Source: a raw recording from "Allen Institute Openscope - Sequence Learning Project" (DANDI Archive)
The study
Head-fixed mice on a running wheel passively watch three 2 s natural movie clips (A, B, C; greyscale footage of mice and their surroundings) while a multi-plane two-photon microscope images four visual cortical areas at two depths each. Random-order sessions come before and after training sessions with the fixed order A-B-C. The study asks whether cortical neurons come to predict a learned sequence, and whether this is common to several areas.

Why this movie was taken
It is one excerpt of many, not chosen for what it shows, from a training session (A-B-C repeats 154-164 of 500, 15 min in; two earlier training sessions on record). Awake male mouse 690567, 145 days old, Cux2-CreERT2;Camk2a-tTA;Ai93(TITL-GCaMP6f); lateromedial visual cortex (LM), 169 µm deep. GCaMP6f in upper-layer excitatory neurons brightens when a cell fires. Left: fluorescence. Right: same field as dF/F over each pixel's median in this clip, black 0% to white +50%; flickering speckle is noise. 142 frames over 59.32 s (about 0.42 s apart), each averaging 4 raw frames, motion-corrected and smoothed; brief events are blurred. Pixels 1.21 µm. Clips run back to back: C at 0.8 s, A 2.8, B 4.8, and so on. The mouse runs fast (about 55-67 cm/s) from 3 to 33 s, intermittently until 48 s, then is nearly still.

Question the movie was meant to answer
Which cells in this field are active, when, and does their activity relate to the clips, their order or running?

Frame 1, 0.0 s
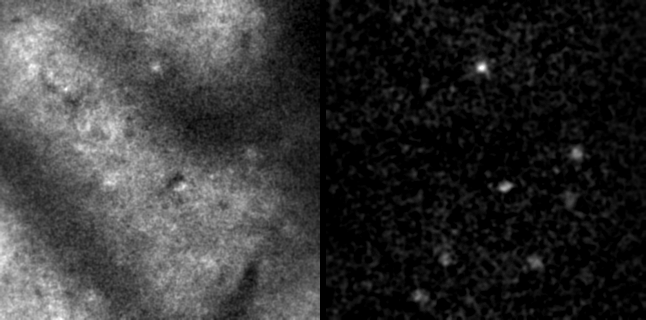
Upper-layer pyramidal neurons of area LM, a higher visual area that receives strong input from V1, are firing sparsely here. Their GCaMP6f binds the calcium that enters during spikes, so a soma brightens within tens to hundreds of milliseconds of a burst and fades over several hundred more. Between the somata, labelled dendrites and axons form the diffuse neuropil glow. The broad dark bands are probably shadows of surface vessels, which hide or dim cells beneath them.

Layer 2/3 neurons combine feedforward visual drive with local recurrent input, feedback and arousal signals, and in mouse visual cortex generally locomotion can raise or lower their responses. Repeated A-B-C training might add prediction: firing tied to the expected next clip. With the order fixed, however, this excerpt alone cannot separate such a signal from a plain response to a clip.

Now clip B is in its last second and fast running has not begun. One soma at the edge of a vessel shadow is strongly active, a second beside a small dark vessel moderately so, and about five others weakly above their own median. The rest of the field stays near baseline, with no shared rise in the neuropil. Whether these cells prefer B must await its repeats.

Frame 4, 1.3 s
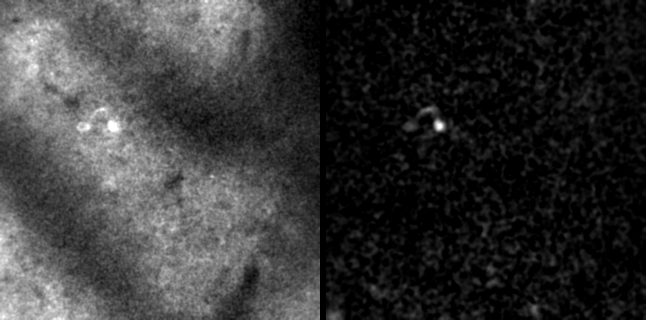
The population switches to a different set of neurons as clip B gives way to C. The soma at the vessel-shadow edge keeps firing through 0.4 s and then falls to near its median, while the cell beside the small vessel goes quiet and a neighbour across that vessel is briefly active. At 0.8 s, about when C starts, a strongly active, elongated spot (one soma with a process, or two touching cells) and a ring-shaped soma light up. The ring is cytoplasm around a nucleus that excludes GCaMP6f.

By 1.3 s the ring-shaped cell has faded and the elongated spot is dimming, while a soma about 30 µm from the spot is now the most active. A thin arc glows beside it, probably a dendrite lying in the imaging plane, into which spikes have carried calcium.

Such brief, successive bursts suggest that different cells respond to different moments of the movie, but spontaneous firing could look the same until the clips repeat. Sustained fast running has not begun and so cannot explain the switch, although speed averages 13 cm/s over these first 3 s, so some movement is possible.

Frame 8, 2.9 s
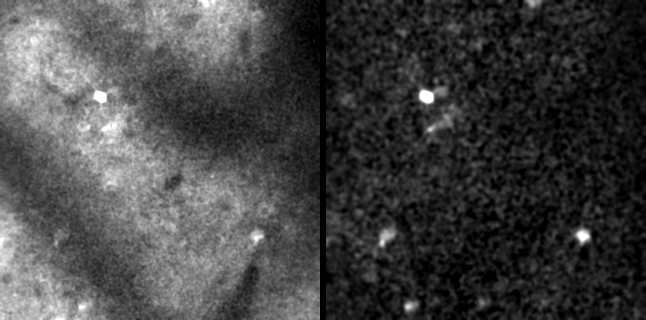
LM goes from near silence to a burst of firing shared by many cells, close to the change from clip C to A and to the start of fast running. The soma active at 1.3 s fires on alone at 1.7 s, and by 2.1 s no cell stands out. The thin arc beside it has already faded by 1.7 s, so it may be a dendrite, which clears calcium faster than a soma, or it may belong to another neuron.

At 2.5 s about eight scattered somata brighten within one frame. By 2.9 s two are still strongly active, while most of the others have faded and several new cells and a branching process have come on. The neuropil now rises across the whole field, to about 6% above its median and well above its level at the preceding clip change, suggesting widespread input.

The first cells probably precede clip A, but each frame averages 0.4 s, so a response to A's onset cannot be excluded. Late-C content, anticipation of A, or arousal building toward running fit equally well; A's later repeats during steady running should help separate them.

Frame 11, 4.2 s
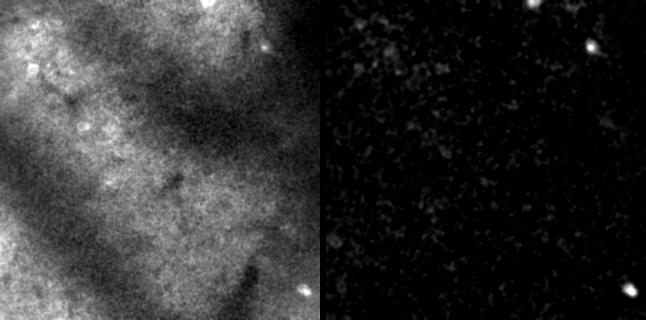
LM fires a broad burst early in clip A and then falls back to very sparse activity, although the mouse is now running fast. By 3.4 s the brightest soma of 2.9 s has dimmed to a faint ring, while five other somata are strongly active and several more weakly so. At 3.8 s some of these are still fading and others join, one of them beneath a vessel shadow. By 4.2 s only three cells stand out: one at the field edge, already bright at 3.8 s, and two newly active.

The neuropil has also dropped, from about 6% above its median at 2.9 s to just over 1% below it, so shared input to the layer has probably weakened, though a small running-related focus shift could contribute.

Sustained running alone therefore does not keep these cells firing. Transient drive from A's opening content, followed by adaptation or inhibition, would fit, as would a brief arousal burst at running onset. The next A, at 8.8 s, offers a test without that onset.

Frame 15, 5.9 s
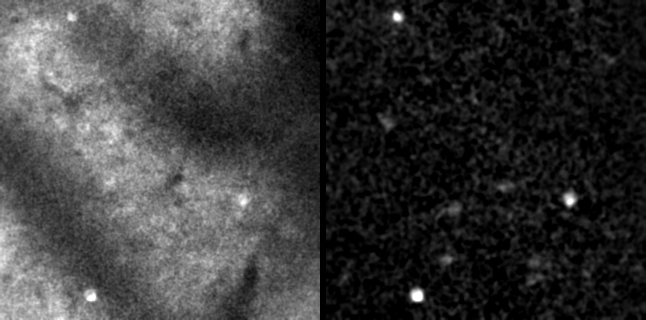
LM hands activity from the last A cells to a new wave as clip B opens, and part of that wave consists of cells already seen the last time B was on screen. As A ends, a soma beside the dark vessel fires strongly while the cells from 4.2 s fade. By 5.0 s, just into B, it is dimming and a central soma and a ring-shaped soma come on. By 5.5 s the ring-shaped cell is the brightest in the field, while a cell touching the central one seems to take over from it. At 5.9 s the ring-shaped cell is still very active, one soma that appeared at 5.5 s fires on and another has strengthened.

The neuropil rises to about 4% above its median at 5.5 s, when around a dozen sites are active, so B's opening also drives the layer broadly, though less than the first A did. Running is fast throughout, so speed alone does not set the neuropil.

B's phase now matches that at 0.0 s. The ring-shaped soma, the cell beside the small vessel and three others that were modestly active then are active again at 5.5-5.9 s, several more strongly. The strongest cell of 0.0 s, at another vessel-shadow edge, stays silent. Shared B content is a likely reason for the overlap, with higher gain during running a possible reason for the stronger responses.

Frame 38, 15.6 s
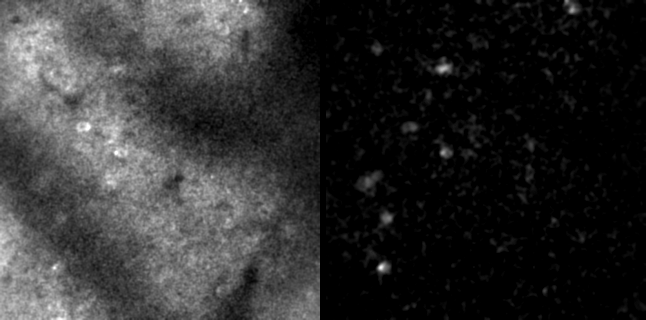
LM replays much of its sequence of neurons each time the A-B-C cycle returns, the clearest evidence so far that firing follows the movie. In B, the ring-shaped soma beyond the broad vessel shadow and the bright soma across the field fire together at 11.8 s as at 5.9 s, with weaker activity at two other matching sites; the 5.9 s soma near the field's edge does not return. A soma at the dark vessel's tip marks the B-to-C change at 6.7 and 12.6 s, and others mark C, including the cell of 1.3-1.7 s, which fires again at 7.6 and 13.5 s. Around the C-to-A change, one soma fires just before A (8.4, 14.3 s), then the two brightest cells of 2.9 s and a third fire together at 8.8 and 14.7 s. The late-A cells of 4.2 s return at 10.1 s. Chance cannot explain so many matches.

Clip A recruits its own set. Around 0.7-0.9 s into A, at 9.7 and 15.6 s, at least six matching sites are active. The brightest cell of 9.7 s is missing at 15.6 s, and a ring-shaped soma that fired strongly at 3.4 s is only weakly active at 15.6 s. Feedforward tuning to particular scenes probably sets when each cell can fire, while internal state and synaptic variability set how strongly.

Both A groups appear during steady fast running, so A can recruit several cells without running onset, although arousal may have enlarged the first burst. Prediction remains inseparable from sensory drive in this fixed order.

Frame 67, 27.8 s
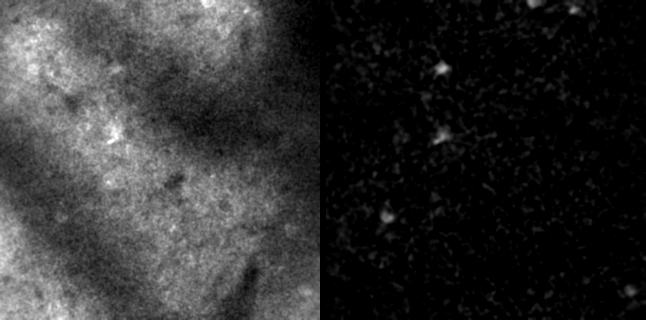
LM keeps stepping through the same cells in every cycle, and its response to A is reliable but very brief. About 0.6 s into A, at 21.5 s, all seven cells of a group seen in the first three As are active again, two strongly; one frame later, at 21.9 s, they are only faintly above their median and the field is almost silent. At 27.3-27.8 s four of the seven clearly fire. A single late moment can therefore look like a failed response when the burst has just ended.

The size of the response does vary. The peak averaged over this group slips from about 37% above baseline in the first A to 30, 24, 24 and now 19%, while the mouse runs fast throughout. Adaptation to the repeated clip or waning arousal after running onset could explain the decline.

In between, strongly active somata mark other moments, and all have fired at the same phase before: the ring-shaped soma in early B (17.2-17.7 and 23.1-23.6 s), the soma at the dark vessel's tip near the B-to-C change (18.9 and 24.8 s), one in C (19.4 and 25.2-25.7 s) and the bright soma around A's onset (20.6-21.0 and 26.5-26.9 s). Their repetition makes tuning to the clips far more likely than spontaneous firing. Most dim within one to three frames, as expected after brief bursts.

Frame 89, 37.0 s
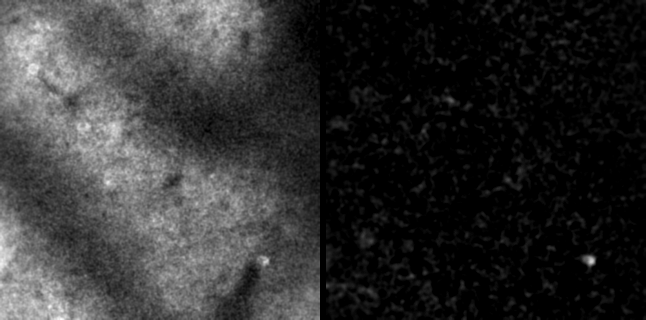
LM repeats its cycle through B, C and the C-to-A change, but recruits few of its usual A cells as fast running ends. The ring-shaped soma and its partners fire in B at 29.4-29.9 s, the late-B and B-to-C cells at 30.3-30.7 s, and two C cells at 31.1-31.6 s, one of them still bright at 32.0 s. One soma then leads the C-to-A change at 32.4 s, and the three cells that fired there before fire strongly at 32.8 s.

At 33.2 s these fade and four others brighten, but only one belongs to the seven-cell group of earlier As. Two of the others are neighbours, at least one of which had been silent at this phase. Speed now averages only 8 cm/s, so lower arousal or a changed gaze may have altered who responds. By 34.1 s the field is nearly silent, yet at 34.5 s a late-A cell that was weak at 4.6 s and silent in the running cycles since fires strongly, so slowing does not simply quieten every cell.

During B the neuropil rises about 4% for over a second, as it has risen early in every B, which favours B's drive over running. A strong group follows at 36.2 s, including the soma beside the small vessel that was active at this phase at 0.0 s and the late-B cell of 30.3 s. As C begins, these fall back and the soma at the dark vessel's tip again marks the change.

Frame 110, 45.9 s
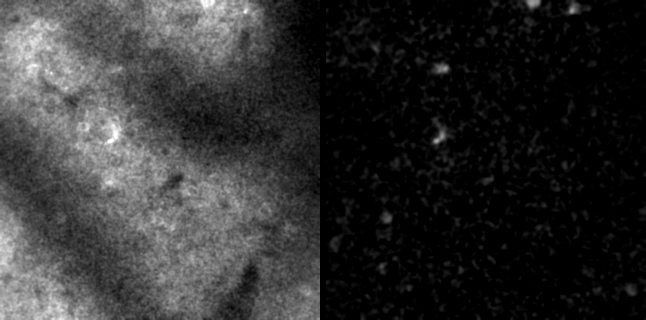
LM loses much of its usual sequence while running is intermittent, then regains the A part as running resumes. The cells that marked C through 31.6 s are nearly silent in both Cs here. At the next C-to-A change, 38.7-39.1 s, two of the three reliable cells still fire strongly but the brightest one barely responds. The A group then fails completely: at 40.0 s, with the mouse stopped, no soma stands out. At 40.4 s the late-A cell of 34.5 s fires again, so this neuron may prefer rest.

B still evokes its cells during rest, though more weakly: the ring-shaped soma at 41.2 s, the soma near the field's edge at 41.7 s and the one beside the small vessel at 42.1 s. Its return at this phase, as at 0.0 and 36.2 s, supports tuning to a B scene.

After one strong soma in mid-C, the four C-to-A cells fire at 44.6 s, and the brightest strengthens further at 45.0 s. By 45.4-45.9 s five of the seven A cells have fired, as speed climbs again to a mean of 41 cm/s. The return argues against a steady decline with time and fits running or arousal raising the gain of visual drive. In V1, pyramidal responses also grow during locomotion (PMC5030095). A shift of gaze between states could contribute. Late-C content, A's onset and anticipation remain inseparable here.

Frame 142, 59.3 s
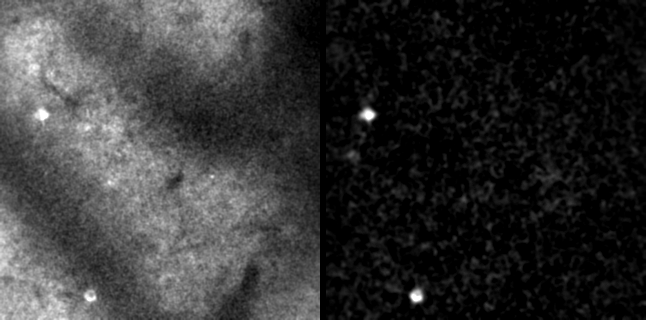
LM runs through its late-A and B cells once more while the mouse still runs, then keeps mainly its B responses once the animal is nearly still. At 46.3-48.0 s the usual late-A, A-to-B and B cells fire, including the ring-shaped soma and a very active soma beside the small vessel. After that, none of the usual C or A group fires in C at 48.9 and 54.9 s or in A at 50.9 and 56.9 s.

Some tuned cells survive the rest. The ring-shaped soma across the broad vessel shadow fires about 0.5 s into B at 53.4 and 59.3 s, with three or four of its usual partners at 53.4-53.9 s, so its drive needs no running. One C-to-A cell still fires at 50.9 and 56.8 s, joined only weakly by two others at 56.8 s. A second strongly active soma at 59.3 s has no counterpart at 53.4 s, so its link to B is open. A few spots in one part of the field at 55.1 s last one frame; brief tissue movement cannot be excluded.

Late in A, the cell of 34.5 and 40.4 s fires at 52.6 s and again, very strongly, at 58.5 s, but not at 46.5 s during running. It may be suppressed by running, the opposite of the A group.

The neuropil still rises 1-3% early in B and sinks 2-3% below its median late in A, so shared visual input persists at rest. Lower arousal probably leaves this drive below threshold for many cells; a changed gaze is an alternative. Prediction remains untested by this fixed order.

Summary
Layer 2/3 excitatory neurons in LM step through a sparse, repeating sequence that spans the whole A-B-C cycle. About 64 of 85 active sites fire at a consistent phase of the 6 s cycle, with preferred moments scattered through all three clips. Each burst loads GCaMP6f with calcium, and most somata fade within one to three frames.

One set marks the C-to-A change: two bright somata and a third fire together at all six changes from 2.5 to 32.8 s and again at 44.6-45.0 s. A brief A group of seven follows about 0.6 s into A, then late-A cells, a ring-shaped soma and partners in B (this soma in every B), a soma at the B-to-C change, and several in C. The sequence is fullest during fast running. When the mouse stops, A and C cells drop out while B cells largely persist.

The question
Which cells and when is well answered: most active cells are locked to the cycle. The same measure finds almost none at wrong periods, or in an excerpt of this mouse's random-order session.

Running is not sufficient, since each cell is silent for most of the cycle during fast running, but it probably sets gain. All seven A cells fire in each of the first four As, four in the fifth, one at 8 cm/s, none at 0-1 cm/s, and five when running resumes at 44.9 s. That return argues against mere elapsed time; gaze and pupil size are not reported and could contribute.

Learned order is not shown. In the random-order excerpt, taken five days earlier before training and with the mouse still, one of the two brightest C-to-A cells fires clearly at five of six C endings, whether A, B, C or grey follows, and not when A follows A, B or grey. Its signal here therefore need not be anticipation of A. A, B and C cells keep their clip preference there too.

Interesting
1. The brightest C-to-A soma differs from its partner: it is strong here during running but almost silent in the earlier random-order excerpt at rest. Running gain, training or drift could explain this. Its cause is open. Comparing C-to-A with C-to-B and C-to-grey in random order after training, matched for running, would separate them.

2. State affects cells unevenly. A and C cells need running, B cells fire at rest, and one late-A cell fires strongly only when the mouse slows or stops (34.5, 40.4, 52.6, 58.5 s). In V1, responses to a repeated movie also keep their timing while their gain drifts over weeks (PMC8397750). Confidence is moderate, from ten cycles. All 500 repeats with pupil and eye position would test gain against gaze.

3. Neuropil rises after most clip onsets, reliably by about 2-4% in B, and sinks 1-3% below its median in late A, even at rest. This could reflect contrast, feedback axons or inhibition. Confidence in the rhythm is good and in its cause low. Regressing out luminance and motion, then imaging labelled axons or interneurons, would help.

